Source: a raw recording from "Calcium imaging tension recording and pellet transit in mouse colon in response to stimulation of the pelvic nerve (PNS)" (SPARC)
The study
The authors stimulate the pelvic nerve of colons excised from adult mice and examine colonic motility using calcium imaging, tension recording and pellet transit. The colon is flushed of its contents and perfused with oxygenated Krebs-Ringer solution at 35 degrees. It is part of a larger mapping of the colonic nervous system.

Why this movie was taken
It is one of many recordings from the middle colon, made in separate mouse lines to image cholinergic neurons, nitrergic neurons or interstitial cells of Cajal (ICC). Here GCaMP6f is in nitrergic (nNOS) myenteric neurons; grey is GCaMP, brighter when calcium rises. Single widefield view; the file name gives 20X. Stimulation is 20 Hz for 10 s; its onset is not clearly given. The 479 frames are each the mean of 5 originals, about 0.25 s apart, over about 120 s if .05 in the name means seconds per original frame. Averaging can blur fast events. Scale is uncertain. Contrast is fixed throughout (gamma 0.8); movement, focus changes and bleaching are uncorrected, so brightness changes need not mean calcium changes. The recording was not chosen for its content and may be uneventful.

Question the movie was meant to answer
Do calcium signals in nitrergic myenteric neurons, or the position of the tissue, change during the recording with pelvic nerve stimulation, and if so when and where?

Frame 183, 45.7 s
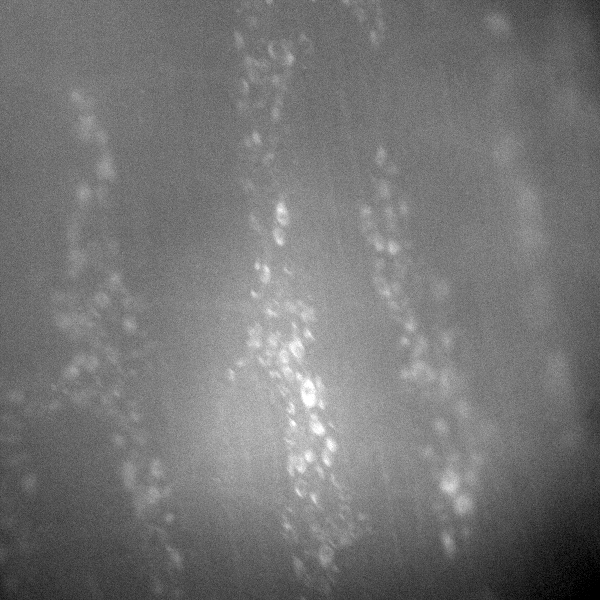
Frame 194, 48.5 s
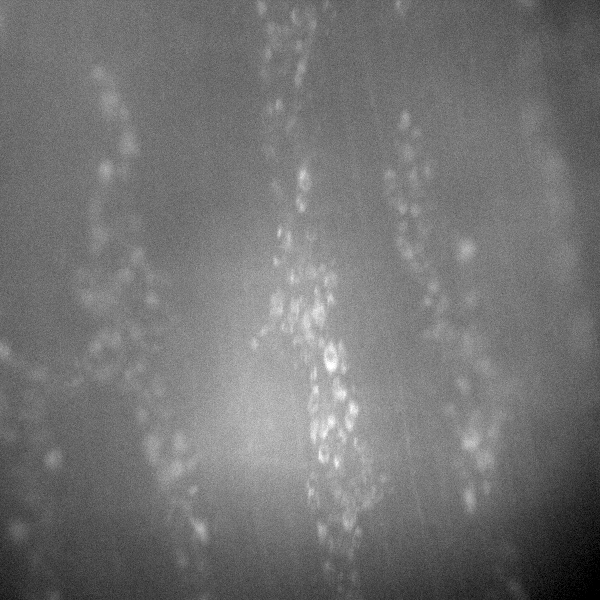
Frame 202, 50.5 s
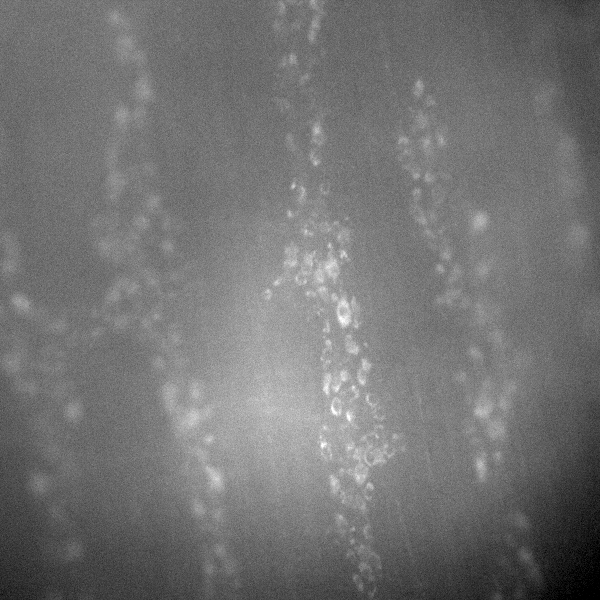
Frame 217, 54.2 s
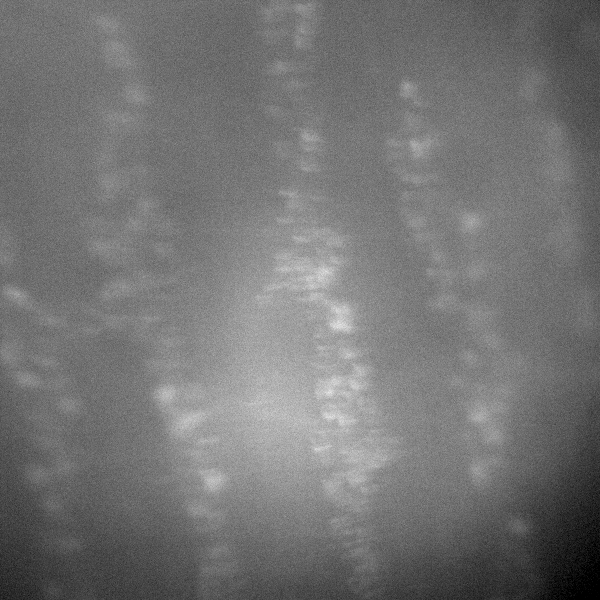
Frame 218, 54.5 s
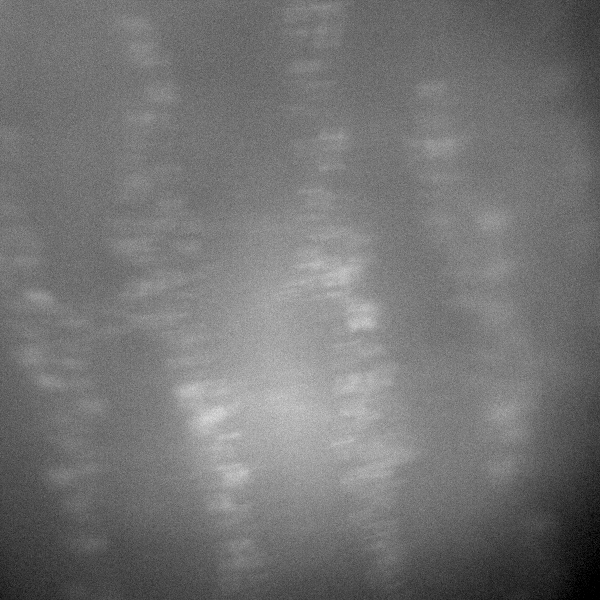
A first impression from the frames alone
The largest soma may stay raised while its neighbours pause. In sampled frames this cell is the most conspicuous soma of the strip at 44.4, 45.7, 47.9, 48.5, 50.5 and 51.2 s. At 50.5-51.2 s small neighbours resolve as sharp dim rings, so defocus of the neighbours does not explain the contrast. By 60.8-61.5 s, and at 10.0 and 102.7 s, it looks closer to the others. The notes use it only as a landmark. Inference: a slow, sustained calcium rise lasting several seconds, unlike the brief flickers elsewhere, in a cell that could be of a different class (for example an interneuron, or a cell with slow synaptic excitation) active during the contraction. Its size and depth may also keep it bright through changes of focus.

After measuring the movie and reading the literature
Big nerve cell stands out as neighbours dim
The largest nerve cell in one strip of mouse colon stands out for about seven seconds, mainly because 9 of 15 measured neighbours are dimmer than usual, while the cell itself shows two small, ordinary brightenings rather than one long rise; large colon nerve cells that stay active while others switch off have already been published.

The question was whether the largest nitrergic soma stays raised for several seconds while its neighbours pause. The tests that matter came out against it. The rise is not continuous: the soma is 1.11 times its median in frames 178-194, back at 0.99 in 195-200, and 1.21 in 201-210. Nor is its contrast with the neighbours beyond chance: 8.9% of time-shifted traces do as well, and 37.5% if the whole movie may be searched. Peaks as high occur at frames 19, 155 and 360.

The visual impression still has a basis. I tracked the ganglion through all 479 frames and measured 16 somata against local background. In frames 178-206 the large soma is 1.205 times the median of its 15 neighbours, the most in any window not overlapping this one. Of those 15, 9 are below 0.95 of their own medians and 6 are in the lowest tenth of their windows; 4 are not low at all. Eight of 15 show half or less of their usual flicker, but by counting peaks only D, E, H and M are clearly quieter, and K and R1 are unchanged. So some neighbours dim; a general pause is not shown.

Could the recording have produced this? In part. Frames 178-198 are streaked, each frame averages five originals, and 12.7% of pixels at the soma are clipped in 178-194, so amplitudes there are unreliable. Steady somata show more scatter too. Matched for sharpness, the large soma is only 1.05 for the full window. The rise at 201-210 is sharp, unclipped and 1.15 when matched, so a small calcium increase there is probable. D, E and M stay low when matched, K and R1 do not in those frames.

What is seen is one cell in one episode. The cause of the dimming, the stimulus time, the contraction phase and the cell class are untested. The only other movie opened images cholinergic neurons and muscle and cannot test the point.

The record names no paper. The nearest work, probably its source, is PMC11937701: about half of nitrergic neurons switch off during contractions, others switch on, and the long-lasting 'on' cells are noticeably larger. PMC4639702 also saw some nNOS neurons quieten and others increase, and took the latter for interneurons. The first reader's idea is thus already in print, and this movie is at best a weak example: small, interrupted and within chance. Nothing is left as new. I score it low.

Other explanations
1. Response of a large 'long on' type neuron during a contraction, about 15%. For: a large soma, raised while some neighbours are low, fits a published class. Against: baseline at 195-200, four equal peaks at other times, a chance level of 8.9%, and small rises where published 'on' responses average 3.06 F/F0 (scales not strictly comparable). Needed and not possible here: stimulus time, contraction phase, cell fill or staining, repeat recordings.
2. Focus, motion blur, averaging or clipping alone, about 15%. For: frames 178-198 are streaked; 12.7% clipping in 178-194; steady somata I and J also rise there (1.14, 1.03); scatter rises in steady somata too; matched for sharpness the large soma is only 1.05-1.06x for 178-206 and 178-194; its correlation with sharpness is -0.4. Against: the rise at 201-210 is sharp, unclipped, 1.15x when matched, and D, E and M go the other way.

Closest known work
Nearest: PMC11937701 (opened in part): same region, probably the same line and stimulus; some nitrergic neurons stop during contraction while others, the largest of them, stay on. Differs: those responses are large and begin just after contraction onset; here the rise is small, interrupted and not tied to a known onset. Nothing is left as new with any confidence.
PMC4639702 (opened in part): nNOS-GCaMP3 colon; some nNOS neurons reduce transients during the motor complex (taken as inhibitory motor neurons), others increase at its onset (taken as interneurons). Differs: in the passages read, no size link for nitrergic cells.
PMC8976817 (not opened, abstract only): sizes of gastric nitric oxide synthase neurons in rat; anatomy, no calcium.

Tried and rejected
Tested and not upheld: one continuous rise (0.99x at 195-200); a contrast beyond chance (8.9% of time shifts, 37.5% with search over the movie); uniqueness of the rise (peaks at 19, 155, 360, 464); a general pause of neighbours (C, I, J, G not low; peak counts lower clearly in only D, E, H, M). Causes tested for the large soma: tissue position (r = -0.06 in x, 0.17 in y) and background level (r about 0), choice of background (six variants agree in direction). Control: flickers in P (frames 40-80) and K are recovered by the same traces. Frames 213-240 were left out as displaced and defocused; nearly every trace falls there. The other movie could not serve as replicate or negative control. Searches in checks found no closer paper.
Corrections to my first draft: 'ten other somata' is 11 or 12 by window rule; the peak counts, the raised scatter in steady somata and the clipping had been left out.

